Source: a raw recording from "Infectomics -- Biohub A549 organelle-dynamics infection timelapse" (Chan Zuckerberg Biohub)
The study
The archive films live human A549 lung adenocarcinoma cells carrying fluorescent organelle reporters, uninfected or infected with Zika or dengue virus, on a combined label-free and light-sheet microscope. With this marker there are 45 dengue fields (five wells) and 9 uninfected fields (one well). Fields of one well can overlap, so they are not independent replicates.

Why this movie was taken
It is one field of well B2, dengue virus at MOI 5, and was not chosen for what it shows. Left panel: fluorescence, green = TOMM20 (mitochondria), magenta = pAL40 (viral infection reporter). From general knowledge, not the record, sensors of this kind are anchored in the endoplasmic reticulum and move into the nucleus once the viral protease cuts them. Right panel: label-free phase of the same field, one plane. 67 frames, 30 min apart, from 4 to 37 h after infection (taking the archive's 'hours post perturbation' as the first frame); 0.227 µm per pixel. Fluorescence is a projection that may not span the whole cell depth, shown with gamma 0.7 and fixed contrast; the brightest parts can saturate. Bleaching, drift and focus are not corrected.

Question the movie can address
Do the reporter's location and brightness, the mitochondria and the cells' shape and number change over these hours, and if so when and in which cells?

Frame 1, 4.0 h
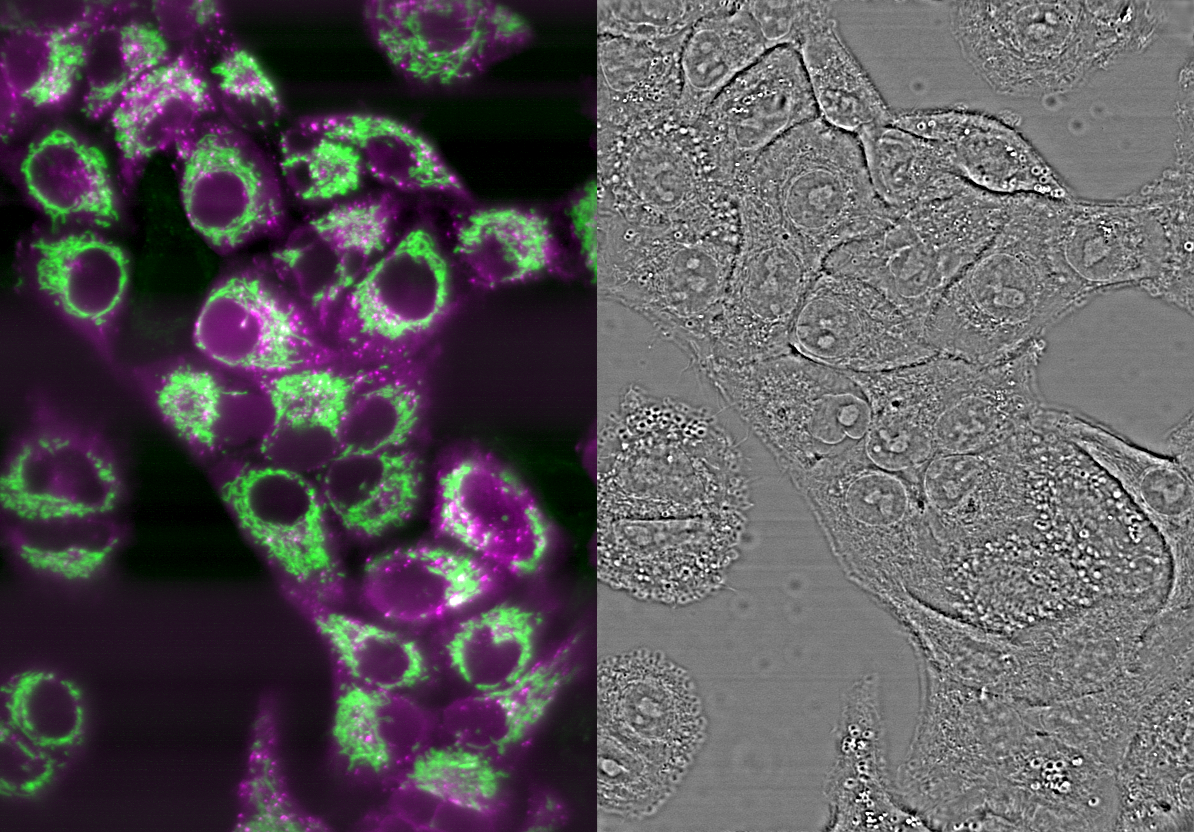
A549 cells are lung epithelial tumour cells that grow as a cohesive sheet, and here they form an island with free edges plus a few outlying cells. TOMM20, an import receptor of the outer mitochondrial membrane, shows a filamentous mitochondrial network wrapped around the nucleus or massed on one side of it. In general, dengue enters by endocytosis and its RNA is translated at the ER. The polyprotein includes the NS2B-NS3 protease, which should cut pAL40 free to enter the nucleus. The movie can therefore ask which cells build up protease activity, and whether mitochondria and cell shape change with it.

At 4 h, the cells show no clear sign of infection. Most nuclei hold less reporter than the surrounding cytoplasm, where pAL40 is diffuse with scattered puncta, possibly endolysosomal. Reporter level varies: two neighbouring cells in the lower part of the island are brighter, and a few nuclei carry a moderate haze. That probably reflects unequal expression or signal from cytoplasm above and below the nucleus, rather than early cleavage. The cells are spread, with distinct nucleoli, and several are packed with refractile granules, perhaps lipid droplets or the lamellar bodies known in this line. These differences are the baseline against which later change must be judged.

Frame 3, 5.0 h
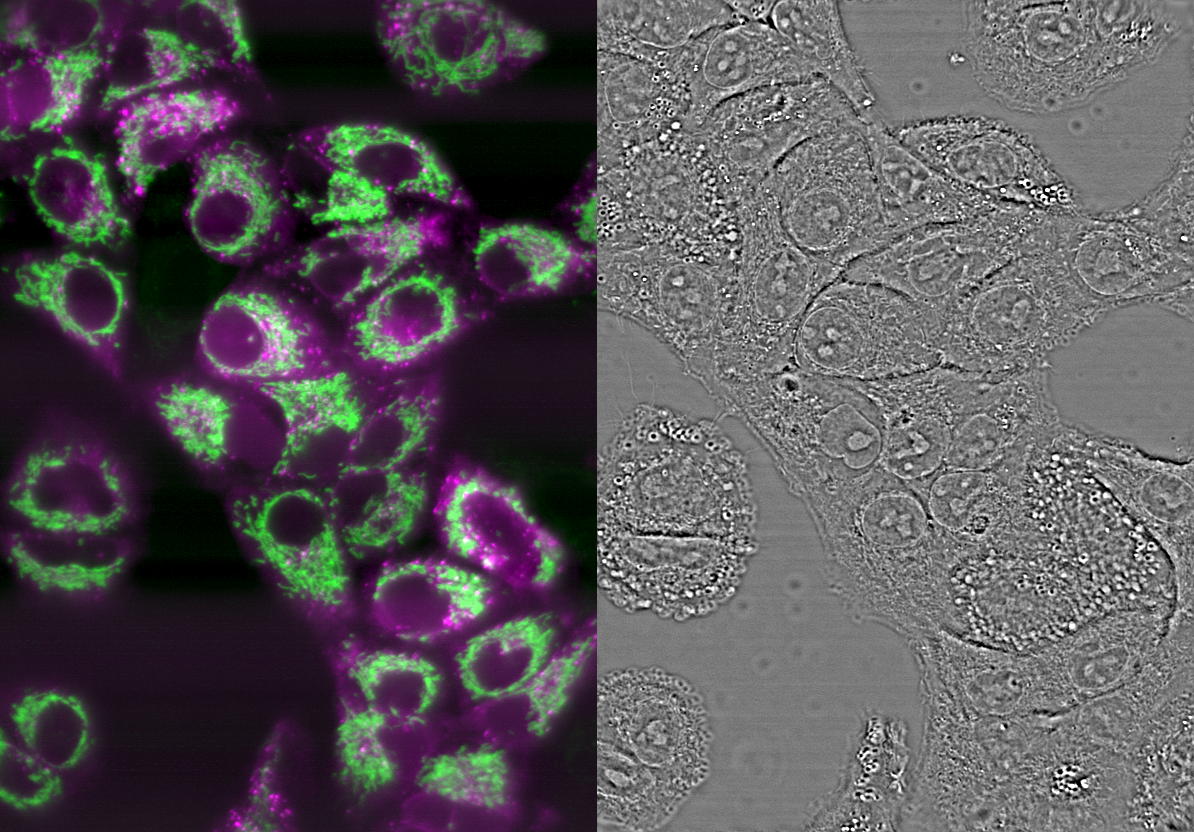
The island is still remodelling as a living epithelium, with no sign that viral protease has begun to release pAL40. Over this hour, nuclei stay darker than the perinuclear reporter and none fills progressively. In the lower of the two bright neighbours, the nuclear haze dims by about a tenth by 5 h, but its cytoplasm dims equally and so does the whole field. The haze is therefore most simply cytoplasm above and below the nucleus rather than cleaved sensor. In another cell, pAL40 puncta gather over one side of the nucleus without filling it, so they probably lie in vesicles or ER above or below it.

The mitochondria remain filamentous and keep rearranging around the nuclei, presumably carried along microtubules as the cells shift. A centrally placed cell keeps a small spot positive for both markers within its nuclear outline, perhaps cytoplasm in a nuclear-envelope fold. The tapered outlier draws back its tip, consistent with ordinary motility. No cell visibly divides, rounds up or detaches.

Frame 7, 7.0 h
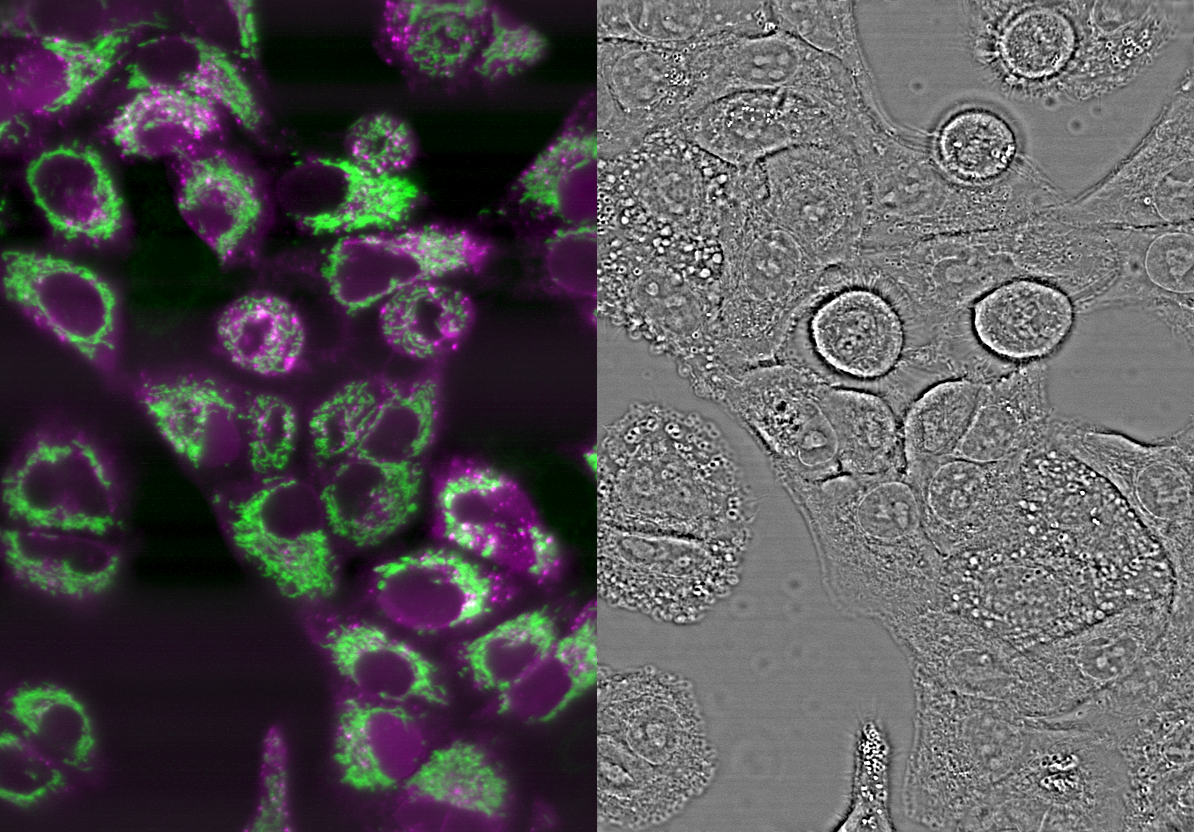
Several cells are probably entering mitosis, and one appears to have already divided. Between 6.5 and 7 h, the central cell with the nuclear spot, its neighbour to the right, the granular cell at the upper notch and one cell of the upper outlying group all draw in to smooth, refractile spheres. In the two central cells, no nucleoli remain clear and mitochondria spread around a cleared centre, as expected when chromosomes condense and the nuclear envelope breaks down. Just below, a spread cell became angular by 6.5 h and is replaced at 7 h by two small, narrow cells facing each other, probably daughters.

Early death or detachment could also round cells, but there is no blebbing and TOMM20 stays structured. Reporter within a rounded cell cannot indicate cleavage if the envelope has opened.

A first hint of protease activity appears near the island's lower end. There a nucleus gains nearly half its pAL40 signal between 5 and 7 h, while the field as a whole dims, and by 7 h it slightly outshines its cytoplasm. That cell has not rounded, so early import of cut sensor is the likeliest reading, though the excess is small. In most other cells the nuclear haze is no brighter than its cytoplasm, and protease activity remains undemonstrated.

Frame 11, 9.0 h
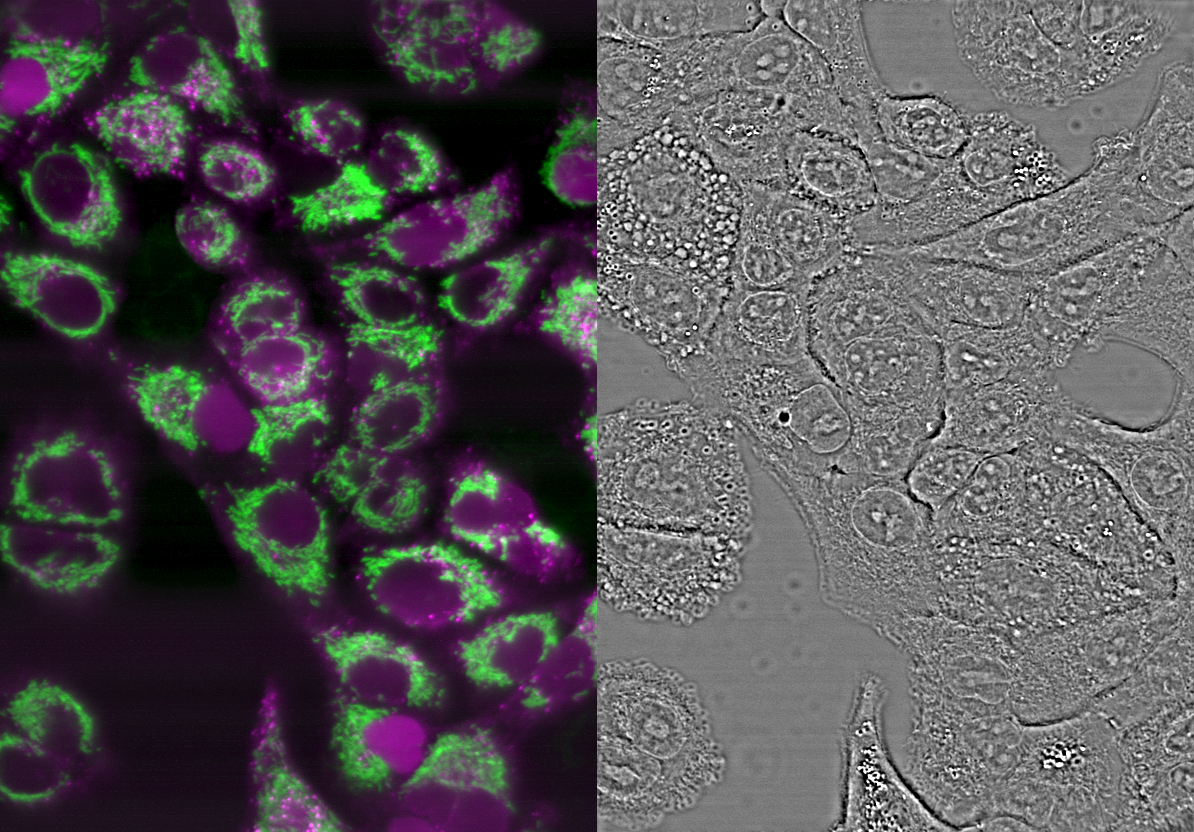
Viral protease is probably now active in a subset of cells. The nucleus near the island's lower end leads, its pAL40 nearly doubling between 7 and 9 h. A left-margin nucleus stays level until about 8 h, then brightens, and both outshine their cytoplasm by 9 h. A nucleus in the upper left corner also ends this way, and several others fill less strongly. The left-margin cell never rounds and keeps a clear nuclear outline, so envelope breakdown cannot explain its filling. With a related ER-anchored dengue reporter in another cell line, translocation also began about 8 h after infection (PMC9640912). Staggered timing may reflect differences in viral entry or translation. TOMM20 in both cells stays structured beside the nucleus.

Mitosis is confirmed rather than death: by 7.5 h the two central spheres and the notch cell each become a pair, which then respreads with re-formed nuclei. A cell below the central pairs follows by 8 h. By 8.5 h another beside the granular cells divides, as apparently does an adjoining cell that expresses neither marker and whose infection the reporter therefore cannot report. The rounded upper outlier flattens, its division unclear. So the infected culture is still proliferating.

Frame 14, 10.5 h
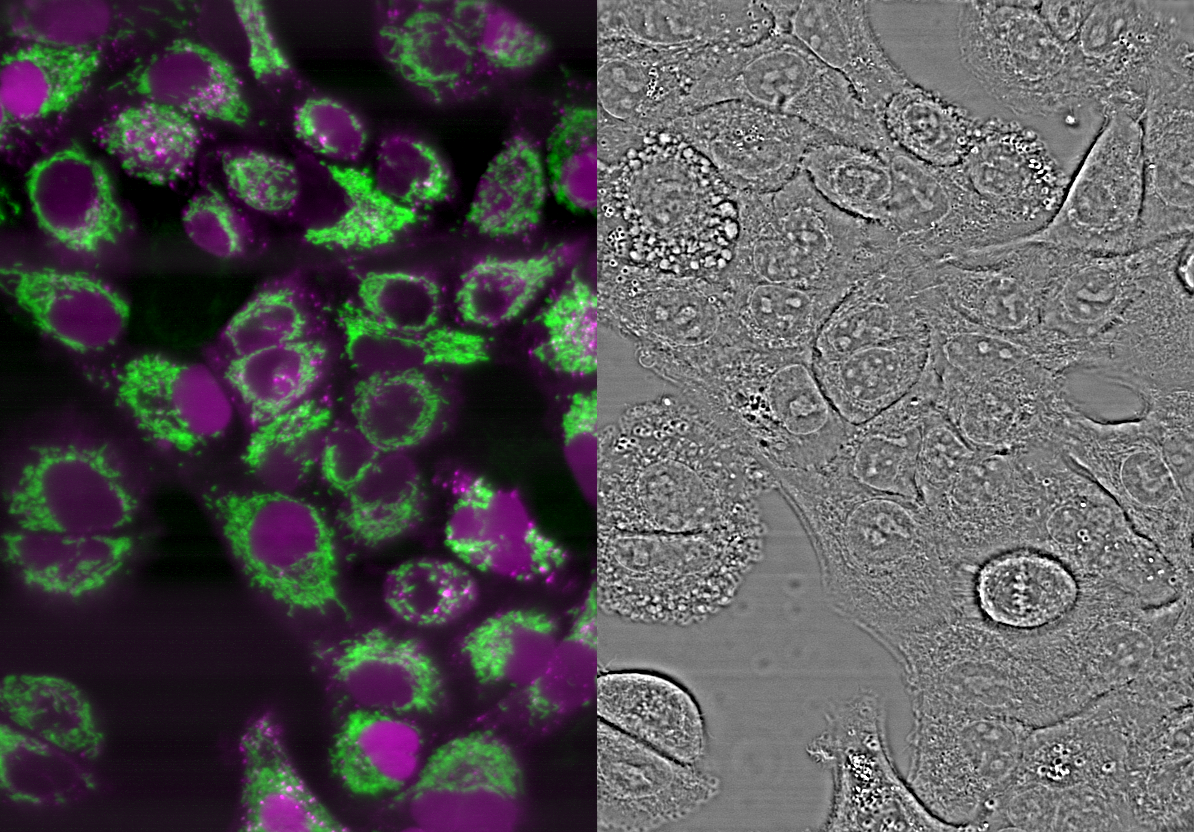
Reporter release is spreading to more cells, while the culture still divides and moves. In the broad cell on the island's lower-left edge, nuclear pAL40 nearly doubles between 9 and 10.5 h and outshines the surrounding cytoplasm. The spread cell to its right, whose pAL40 puncta and TOMM20 clumps flank the nucleus, and the tapered outlier follow the same course. Probably their NS2B-NS3 has now accumulated enough to cut the sensor. The left-margin nucleus keeps gaining too, more slowly, so release and import there have not yet levelled off.

A cell in the lower island then rounds within half an hour after 10 h and lines up its chromosomes on a metaphase plate. Its mitochondria scatter as short pieces and its nuclear reporter disperses, as expected once the envelope opens; this is not reversed infection. Until then its nuclear pAL40 had never risen above the 4 h level or above its cytoplasm, so it gives no evidence that protease was active before mitosis.

The upper lower-left outlier retracts to a smooth dome, cause unclear, and neighbouring cells advance to narrow the gap at the right margin. No cell visibly dies.

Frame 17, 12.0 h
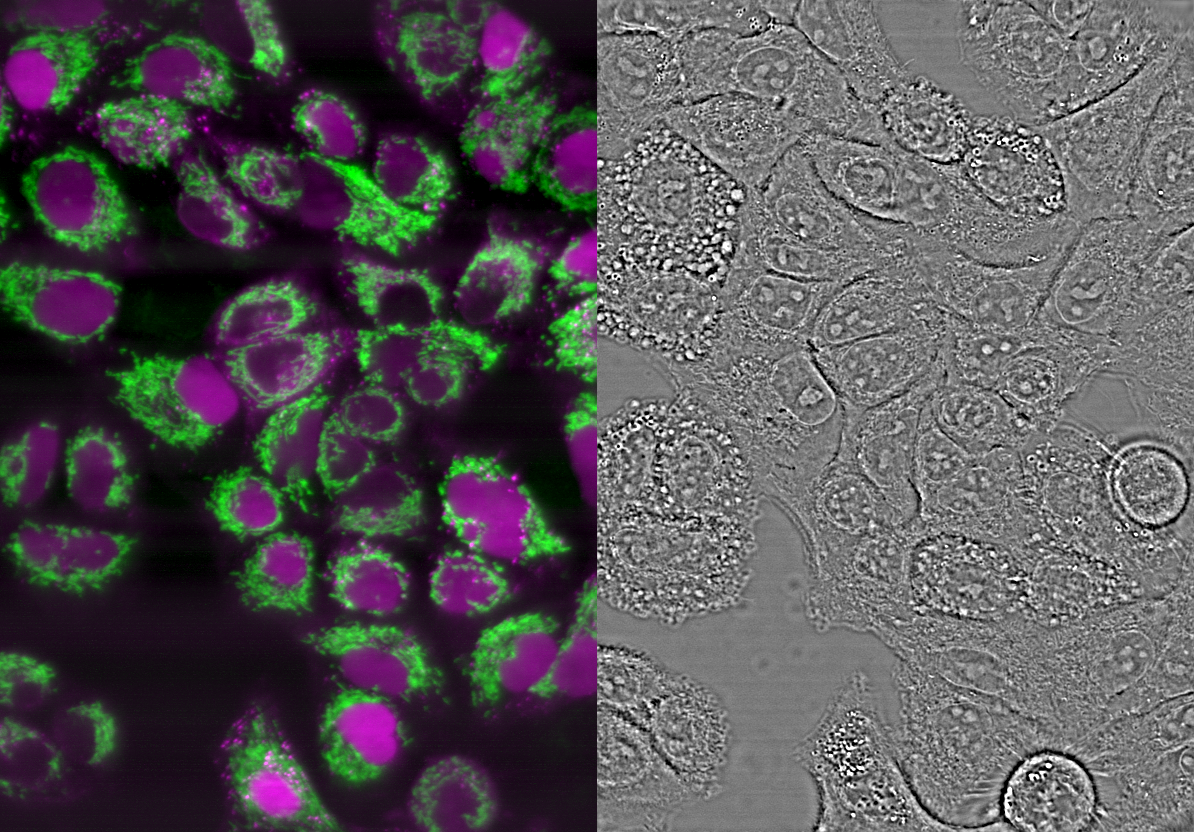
Infected cells are still dividing, and at least one divides after its protease has acted. The lower-left edge cell, whose nucleus had filled with pAL40 by 10.5 h, rounds at 11 h and its reporter disperses. By 11.5 h it is two cells, and by 12 h both small nuclei again outshine their cytoplasm. Cleaved reporter was probably re-imported once the envelopes re-formed. The metaphase cell also divides, and by 11.5 h its daughters' nuclei hold about twice the pAL40 of the parent nucleus. Because the parent had shown only haze below its cytoplasm, sensor may have been cut around mitosis, or a little cut sensor may be concentrated in two small nuclei. By contrast, a central cell with a dim nucleus divides into two dim daughters, so nuclear re-formation alone does not produce the signal.

The upper left-margin cell divides too, as does the retracted dome, which was therefore mitotic. A lower-edge cell with a large, smooth, filled nucleus has just rounded. Near the right margin another rounds with neither marker detectable, so its infection cannot be judged.

Release spreads: nuclear pAL40 rises strongly in an upper-right cell. TOMM20 networks re-form around daughter nuclei, and no death is evident.

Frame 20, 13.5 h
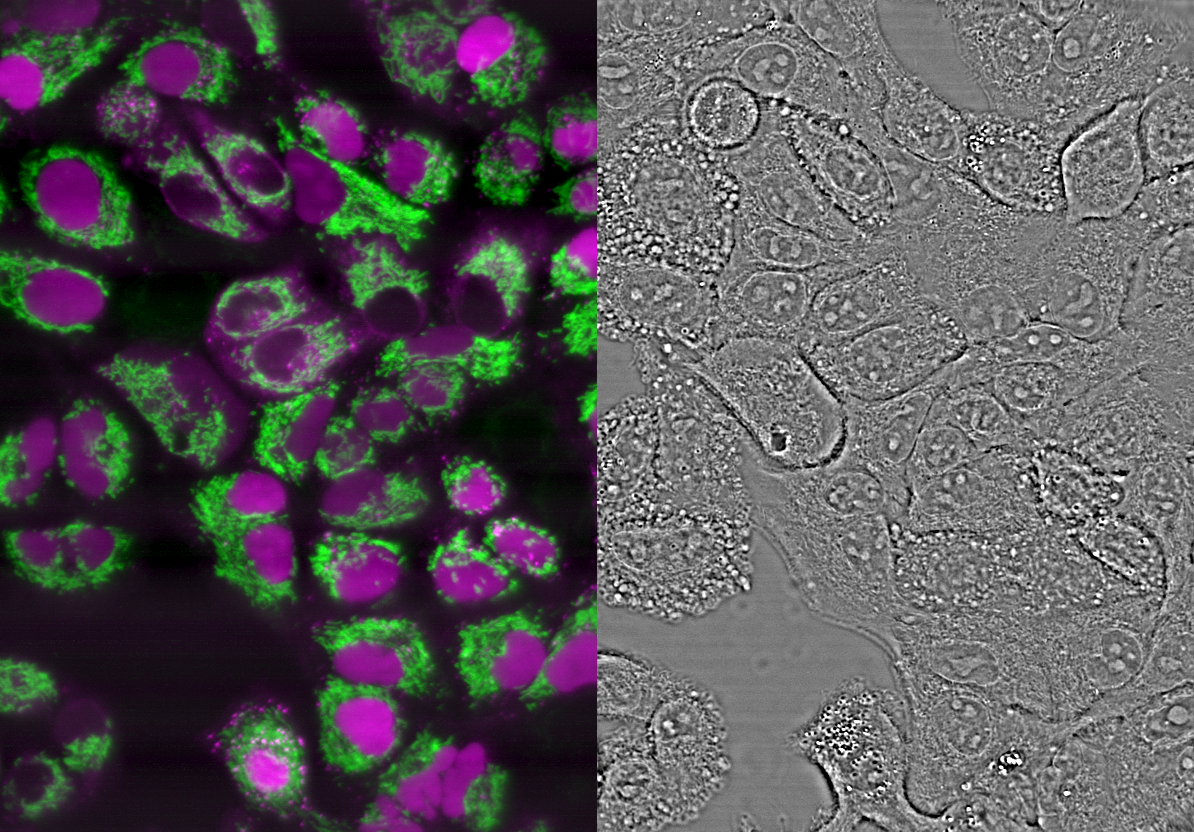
Protease-positive cells keep cycling, so strong reporter release still does not mark cell-cycle arrest. In the lower-right island, a cell with a large, intensely pAL40-filled, irregular nucleus loses that pattern by 12.5 h. Its mitochondria break into scattered pieces as the envelope presumably opens, and by 13.5 h two small daughters have refilled nuclei. The rounded lower-edge cell has divided by 12.5 h, and its daughters' nuclei fill strongly over the next hour, repeating the release and re-import seen before. By 13.5 h those nuclei form several rounded lobes although the parent nucleus was smooth, so faulty chromosome segregation in this division is likely. The right-margin sphere without either marker also becomes a pair by 12.5 h.

A brightly filled cell on the left margin loses its nuclear reporter between 13 and 13.5 h and becomes smooth and dome-like without a clear nuclear outline. It is probably entering mitosis, but TOMM20 is still filamentous and envelope rupture remains possible; division would decide. An upper-left cell also rounds up.

Nuclear pAL40 rises modestly in several upper cells, whereas two central neighbours keep dark nuclei, so release remains uneven. No cell is clearly dying.

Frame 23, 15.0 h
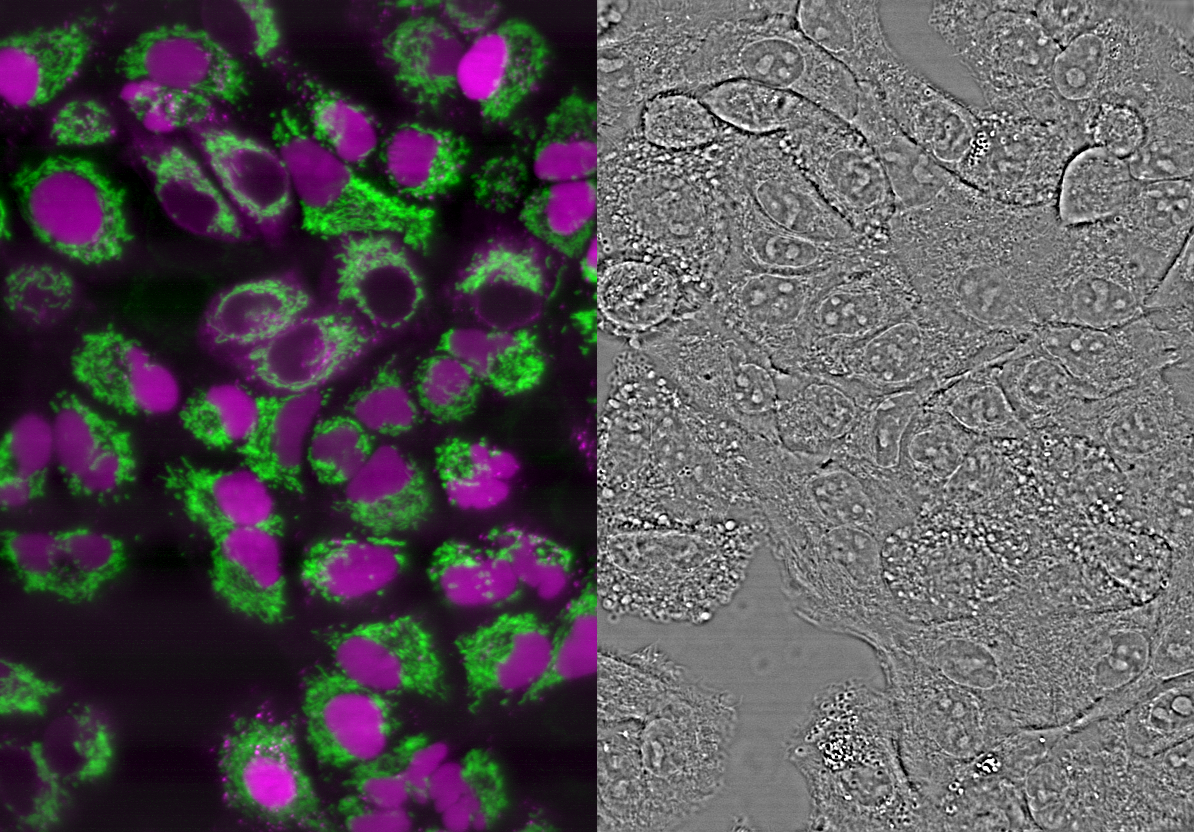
Reporter-positive cells keep dividing, and the doubtful left-margin cell was entering mitosis, not rupturing its nuclear envelope. It splits by 14 h, and over the next hour pAL40 fills both daughter nuclei, consistent with re-import of already cleaved sensor. Another strongly filled left-margin cell now repeats the sequence: its nucleus empties at 14.5 h before the cell rounds with sparse mitochondrial pieces at 15 h. Nuclear loss can thus precede full rounding, probably as the envelope starts to open.

The rounded upper-left cell also divides by 14 h. One daughter's nucleus refills while the other stays dim, perhaps because it is still rounded or lies partly outside the projection. Near the upper right margin, a cell loses moderate nuclear pAL40, rounds at 14.5 h and is probably dividing at 15 h.

Two families now carry misshapen nuclei. The lower-right island daughters develop lobed nuclei, as their parent's was irregular, and the lower-edge daughters keep several rounded lobes although their parent's nucleus was smooth. Faulty chromosome segregation is possible in both, but not necessarily viral. Two central neighbours still have dark nuclei and filamentous TOMM20, so release remains uneven. No death is evident.

